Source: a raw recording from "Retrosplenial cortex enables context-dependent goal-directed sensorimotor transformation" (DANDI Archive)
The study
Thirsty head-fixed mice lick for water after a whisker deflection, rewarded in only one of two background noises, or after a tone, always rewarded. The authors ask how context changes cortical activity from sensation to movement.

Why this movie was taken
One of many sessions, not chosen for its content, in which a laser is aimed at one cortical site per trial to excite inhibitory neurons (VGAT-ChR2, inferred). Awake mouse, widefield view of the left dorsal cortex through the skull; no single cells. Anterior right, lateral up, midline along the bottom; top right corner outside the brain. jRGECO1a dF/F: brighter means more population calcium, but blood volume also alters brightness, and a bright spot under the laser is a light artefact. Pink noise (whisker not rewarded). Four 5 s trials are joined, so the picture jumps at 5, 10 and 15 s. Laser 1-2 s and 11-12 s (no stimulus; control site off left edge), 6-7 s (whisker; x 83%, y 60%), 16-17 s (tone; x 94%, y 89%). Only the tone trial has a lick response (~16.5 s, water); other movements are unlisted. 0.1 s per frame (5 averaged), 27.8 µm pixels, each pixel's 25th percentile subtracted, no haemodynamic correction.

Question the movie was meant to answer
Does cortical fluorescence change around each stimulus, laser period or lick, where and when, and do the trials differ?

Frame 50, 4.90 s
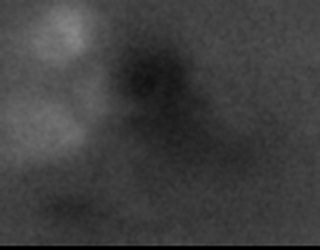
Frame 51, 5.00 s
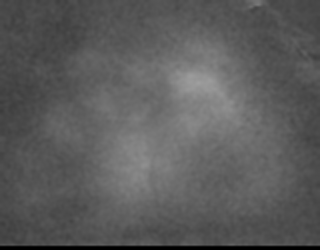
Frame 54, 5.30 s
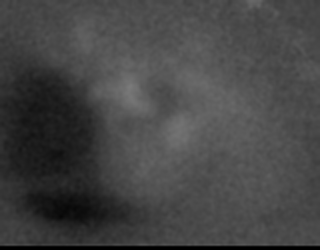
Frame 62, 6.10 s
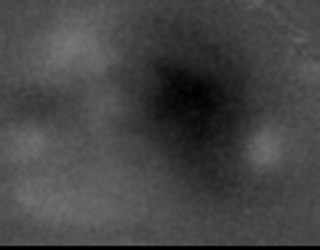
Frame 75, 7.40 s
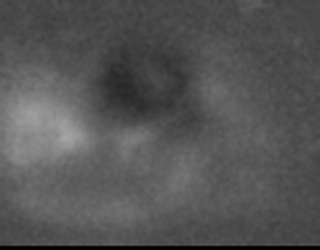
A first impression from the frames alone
Frontal laser in the whisker trial accompanies a deep, laser-long trough displaced from the target. Seen: a shallow lull present from 5.6 s deepens at laser onset, grows through the laser second and disperses over about 0.3 s after it. The trough is centred well away from the artefact spot. Inference: silencing frontal cells may remove excitation that sensorimotor cortex needs, so the largest effect appears in a connected area. The pre-existing lull suggests that cortical state helps set the size. Direct light spread or a spontaneous lull prolonged by chance are alternatives.

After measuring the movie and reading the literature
Frontal laser coincides with a wide sensorimotor dip
In one trial, while a laser probably excited inhibitory cells in a mouse's frontal cortex for one second, calcium signal fell across a wide stretch of movement and touch cortex behind the beam; this fits the known spread of such silencing, but one trial cannot prove the laser caused it or that a remote area was hit hardest.

What is missing comes first: one trial at this site, no light-off whisker trial without a lick from this mouse, no spikes, and a display that clips the deepest values. Cause cannot be shown here.

The dip itself is real. With the laser on anterolateral motor cortex (ALM), fluorescence fell across tongue/jaw, whisker-motor and part of whisker somatosensory cortex, stayed low for the laser second and recovered within about 0.3 s. Tongue/jaw S1 averaged -3.3%; no comparable non-laser window in this movie went below zero. Baseline subtraction is constant per pixel and averaging covers 0.1 s, so processing did not create it.

Where it is deepest is partly settled. Blue light makes jRGECO1a glow, hiding the inner 0.7 mm. Outside that, the dip is continuous from about 0.8 mm and lopsided to the rear. The largest absolute drop is at tongue/jaw S1, 2.3 mm away; scaled by resting variability it moves toward whisker-motor cortex but still peaks 1.2-2 mm from the beam. Whether the target fell as much is unknown.

The earlier lull is patchy and reaches the laser pattern only once light is on, though tongue/jaw S1 was already falling. In four non-laser episodes with a similar fall, three rebounded and one stayed low for about a second. State may contribute; one trial cannot show that it sets the size.

Across 16 laser trials in jRGECO1a mice, tongue/jaw S1 fell below its non-laser range in 2 of 4 on-brain trials without a lick (both this mouse, one with a retrosplenial target and no stimulus), 0 of 4 off-brain trials without a lick, and 0 of 8 lick trials. Neither the frontal site nor the whisker stimulus is needed for such a dip. These counts are too small for a firm conclusion, and three of the four off-brain trials had large troughs of their own, posteriorly. Recovery order, which spreading inhibition might predict, was inconsistent: later with distance here, the reverse in the retrosplenial trial.

The likeliest account is ordinary: exciting inhibitory neurons silences a site and connected cortex loses excitation. The source paper reports widespread decreases during laser inhibition, absent without ChR2, and spike recordings show spread of a millimetre or more, ALM included. A spontaneous lull and whisker-evoked orofacial suppression remain open.

Not found in print: an ALM-to-tongue/jaw-S1 dip mapped against distance. Settling it needs unclipped averages by site, light-off trials matched for pre-laser level, and spikes at the target.

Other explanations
1. Spontaneous quiet-state lull coinciding with, or prolonged by, the laser (25%). For: decline from 5.5 s; in laser-free 16214007, frames 40-46 (about 1 s, at display floor) average -2.1 in tjS1 and -1.7 in wS1. Matched test: of 4 separate non-laser episodes in PB185 movies with a similar preceding fall in tjS1, 1 stayed low for the next 0.9 s and 3 rebounded. Against: the one that stayed low largely spared wM1/2 (-0.31%) and the wM-tjS1 midpoint (-0.9 against -2.55).
2. Whisker-evoked or no-lick suppression of orofacial cortex (10%). For: PMC8285666 reports tjM1/tjS1 suppression after a whisker stimulus. Against: transient, in hit trials of a delay task; 013 trial 4 had no stimulus. The needed control trial is not in the files.
3. Light-evoked arousal or visual effect (under 5% as sole cause). For: off-brain beams also coincide with troughs. Against: posterior, with frontal cortex little changed. Whether that beam reached posterior cortex is unknown.
4. Blood volume, motion, bleaching, splice or display (under 5%). Against: several percent in 0.1-0.3 s, opposite sign in posterior cortex, splices at frames 51 and 101; tdTomato trial shifts are about 1% (laser timing uncertain). Late deepening could include blood.
5. Direct light spread: cannot be excluded near the beam; visible artefact radius is about 0.7 mm and published light spread 0.25-0.5 mm.

PROCESSING: the subtracted 25th percentile is one constant per pixel and 5-frame averaging spans 0.1 s, so neither can create a laser-timed trough. They do affect the zero level, onset timing to 0.1 s and, through clipping, depth and centre. The four-trial excerpt limits every count.

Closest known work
Nearest: PMC13313688 (opened), the source: widespread decreases away from the laser with a local light artefact, as averages shortly after the whisker stimulus. Left as new: one W- trial in which the dip with ALM as target is described against distance.
PMC6892606 (opened): VGAT-ChR2 inhibition, ALM included, spreads 1 mm or more beyond the light by loss of cortical excitation, with a lag at 2 mm. Differs: spikes; suppression described outward from the beam.
PMC8795561 (opened): silencing S1FL, M1 or S2 lowers connected ipsilateral areas. Differs: fMRI, anaesthetised, 20 s.
PMC8285666 (opened): whisker-evoked tjM1/tjS1 suppression without laser. Differs: transient, hit trials, delay task.
PMC8457825 (opened): focal inactivation has mixed distal effects, not simple distance decay. Differs: monkey V1, about 300 um.
PMC13346651 (opened, passages): silencing in a related task, behaviour in the passages read.

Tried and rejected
Corrected on re-check: that wM1/2 lies beside the target (it is 2.0 mm away); that the displacement is merely resting-amplitude scaling (it persists after scaling); that recovery spreads outward from the beam (not consistent). 
Splice artefact: jumps at frames 51 and 101, not here. Whole-frame dimming: rejected, posterior cortex brightens while the centre darkens. Clear whisker S1 response: none (about +0.3 to +0.6% in frames 61-63). Stable pre-laser seed: rejected, pattern unsteady. Frontal site in PB187: only a small local dip by the target (3.9% of pixels) amid large fluctuations. PB187 trial at x 61%, y 31%: wide dip (43% against 19%), but tjS1 not below its non-laser range and contaminated by the nearby spot. Non-laser windows overlap, and 072 reaches 79% and 013 45% leave-one-out without laser, so the chance test is weak across movies. Searches for widefield imaging during ALM silencing gave no direct match; titles and abstracts only.

